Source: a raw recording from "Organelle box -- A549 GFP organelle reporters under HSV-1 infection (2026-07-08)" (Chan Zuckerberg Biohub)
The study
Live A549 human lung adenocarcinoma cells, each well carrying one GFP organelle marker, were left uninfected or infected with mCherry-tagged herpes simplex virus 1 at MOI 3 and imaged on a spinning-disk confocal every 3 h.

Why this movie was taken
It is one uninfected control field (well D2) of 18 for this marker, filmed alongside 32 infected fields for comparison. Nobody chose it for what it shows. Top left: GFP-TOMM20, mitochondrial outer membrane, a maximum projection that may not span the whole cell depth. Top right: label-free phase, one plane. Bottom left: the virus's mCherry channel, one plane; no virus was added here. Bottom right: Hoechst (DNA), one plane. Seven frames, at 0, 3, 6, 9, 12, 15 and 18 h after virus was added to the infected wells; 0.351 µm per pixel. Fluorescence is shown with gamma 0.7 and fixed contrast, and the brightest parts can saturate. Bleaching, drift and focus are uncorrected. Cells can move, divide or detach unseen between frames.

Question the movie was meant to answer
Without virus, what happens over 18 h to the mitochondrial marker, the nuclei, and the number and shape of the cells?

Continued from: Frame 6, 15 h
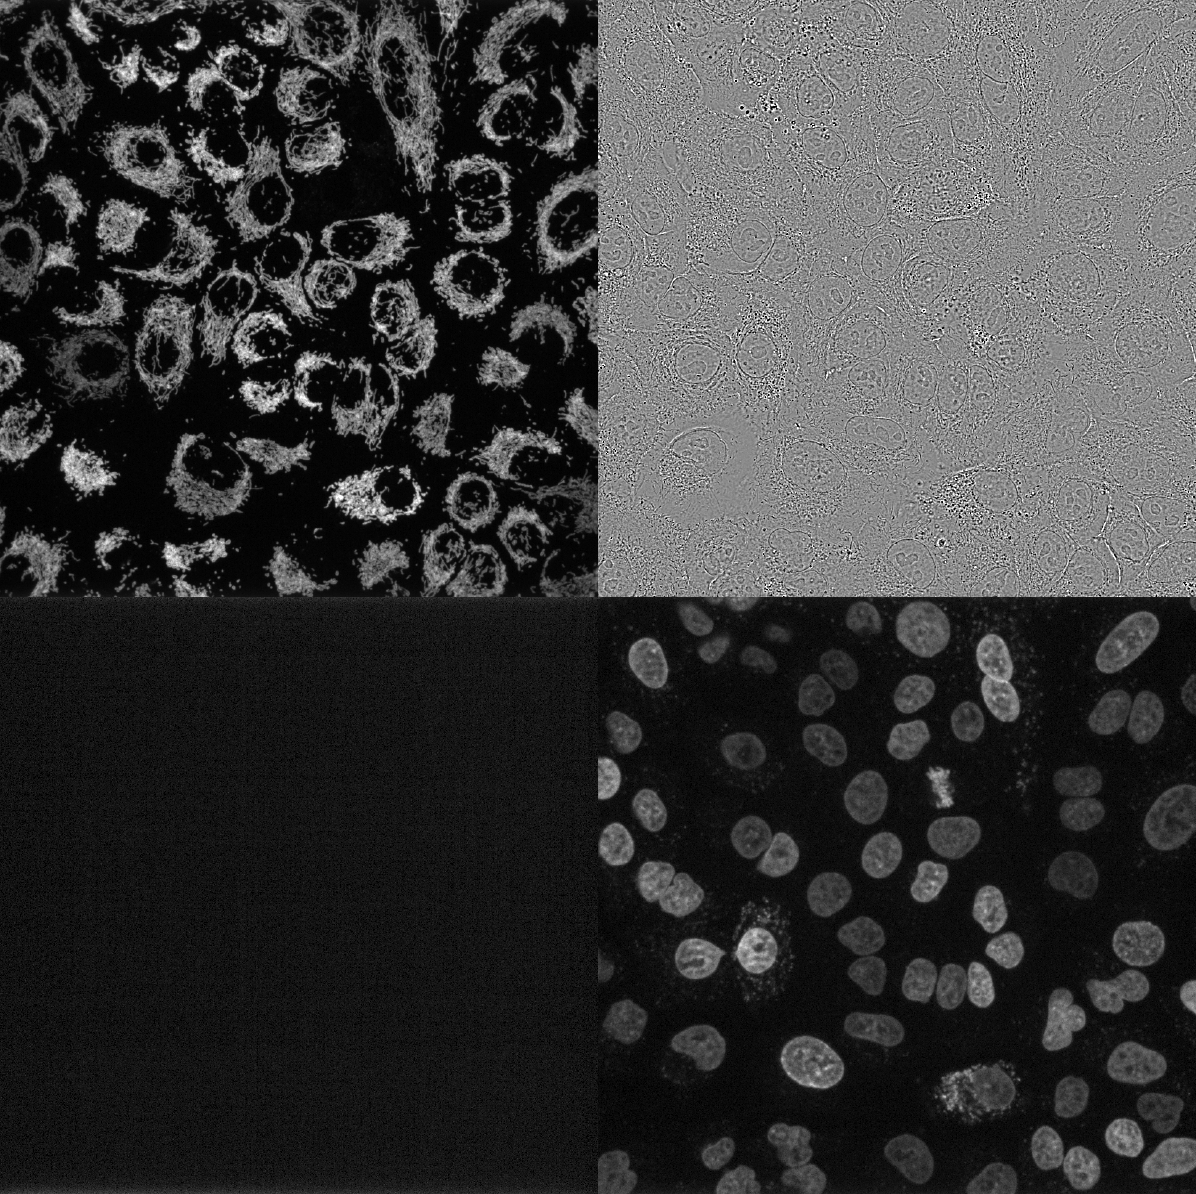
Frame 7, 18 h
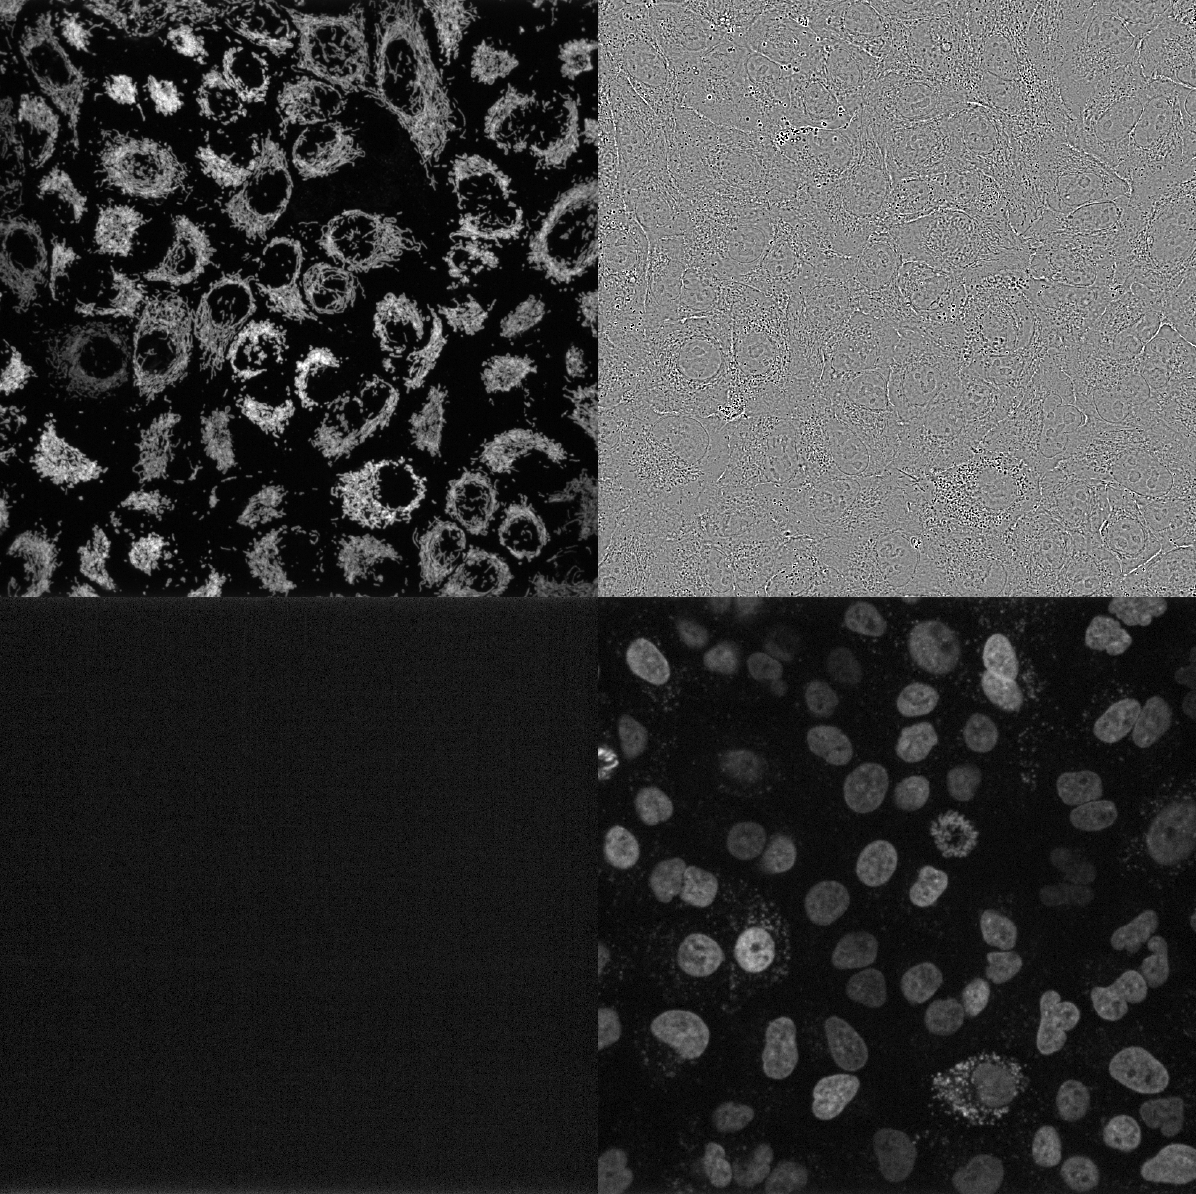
Division continues to the end of this control. The GFP-poor metaphase cell has apparently completed mitosis, with two small nuclei flanking its former plate. On the right, two mothers have also given way to pairs of nuclei, mostly with mitochondria on their outer sides, supporting the 12 h idea that these networks organise away from the sister cell. Near the top right, a large oval nucleus has become two small ones, and another large nucleus, lower in the sheet, appears to have divided too. The two right-hand pairs and the top-right pair have lobed or bumpy nuclei, so the irregularity first striking at 12 h recurs in new divisions.

Beside the new GFP-poor pair, an oval nucleus has become a ring of condensed chromosomes, either a prometaphase rosette or a metaphase plate seen end-on. Long mitochondrial threads remain in this cell, so strong mitotic fission is not evident in every division here. A second cell, cut by the left edge, also has condensed chromosomes.

The tapered nucleus has mostly rounded, keeping only a blunt point toward its sister; a bridge may have resolved or never existed. The granule-filled cell survives, its threadlike mitochondria encircling the nucleus. With mCherry at background, threadlike networks alongside ongoing division argue against sheet-wide mitochondrial damage, but the lobed daughters leave imaging effects on chromosome segregation open.

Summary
This uninfected A549 sheet proliferates by asynchronous division, and each cell passes its mitochondria to its daughters. At 0 h the cells are mostly in interphase, with open substrate over about 14% of the field and threadlike GFP-TOMM20 networks around oval nuclei. Mitotic cells condense their chromatin, and several draw in their edges: an edge cell at 3 h, a rounded late-prometaphase cell at 6 h, a metaphase cell at 9 h, another at 15 h, and a ring of chromosomes plus a cell cut by the border at 18 h. Those caught by 15 h are replaced within one interval by paired small nuclei; daughters usually have their own mitochondria. These can begin as tight clusters and reopen over hours, as the edge daughters did between 6 and 9 h, probably as the cells spread and rebuild their microtubule arrays. Division peaks at about seven mothers by 12 h but continues to the end. Spreading, migration and new daughters cover the open pocket by 12 h, giving a crowded sheet.

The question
Without virus, nuclei rise from about 49 to 75–80 in the field, though cells crossing the borders affect it. Most remain smooth ovals; their median area is about 170 µm² at 0 h, 190 at 6–9 h and 150 at 18 h, with more lobed ones late. Cells go from spread, with free edges, to tightly packed. Mitochondria stay mostly threadlike: pieces under 3 µm hold 7–8% of network length throughout. Rings, crescents and clusters change with division and spreading. Marker-positive area grows from 24% to 34% of the field, but total GFP rises only about 14%, so signal per nucleus falls; dilution and bleaching cannot be separated. Viral mCherry stays at background. The 0, 9 and 18 h frames show this best. The movie answers clearly for number and overall form, but only partly for mitochondrial function, TOMM20 amount and individual lineages: intervals are 3 h and this is one field. Two other uninfected fields also gained nuclei and kept similar mitochondria.

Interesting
1. A long cell near the top seems binucleate: two touching nuclei share one mitochondrial network from 3 to 18 h without dividing. Failed cytokinesis or fusion could explain this. p53 arrest is possible, since A549 cells retain p53 (PMC6835885), but failed cytokinesis alone did not arrest fibroblasts in one study (PMC554097). I am moderately sure of the two nuclei and unsure of the cause. Membrane and p21 staining, with faster imaging, would test it.

2. Lobed nuclei appear in lower-right daughters at 12 h and persist, and several later divisions give more. Missegregation or lamina defects could explain them. Light-exposed SiR-Hoechst, a related dye, disturbs segregation elsewhere (PMC10509460), but another field of this well has lobed nuclei in its first frame, so repeated imaging is not required. The shape is clear; the cause is a guess. Lamin and centromere staining, and unstained wells imaged only at the end, would separate these.

3. The granule-filled cell alternates between rounded and spread, yet survives with bright, threadlike mitochondria and Hoechst specks. It may be stressed or vesicle-rich; survival is clear, mechanism uncertain. LysoTracker would test whether the specks are lysosomal dye, and γH2AX or cGAS staining whether they are damaged or cytosolic DNA.

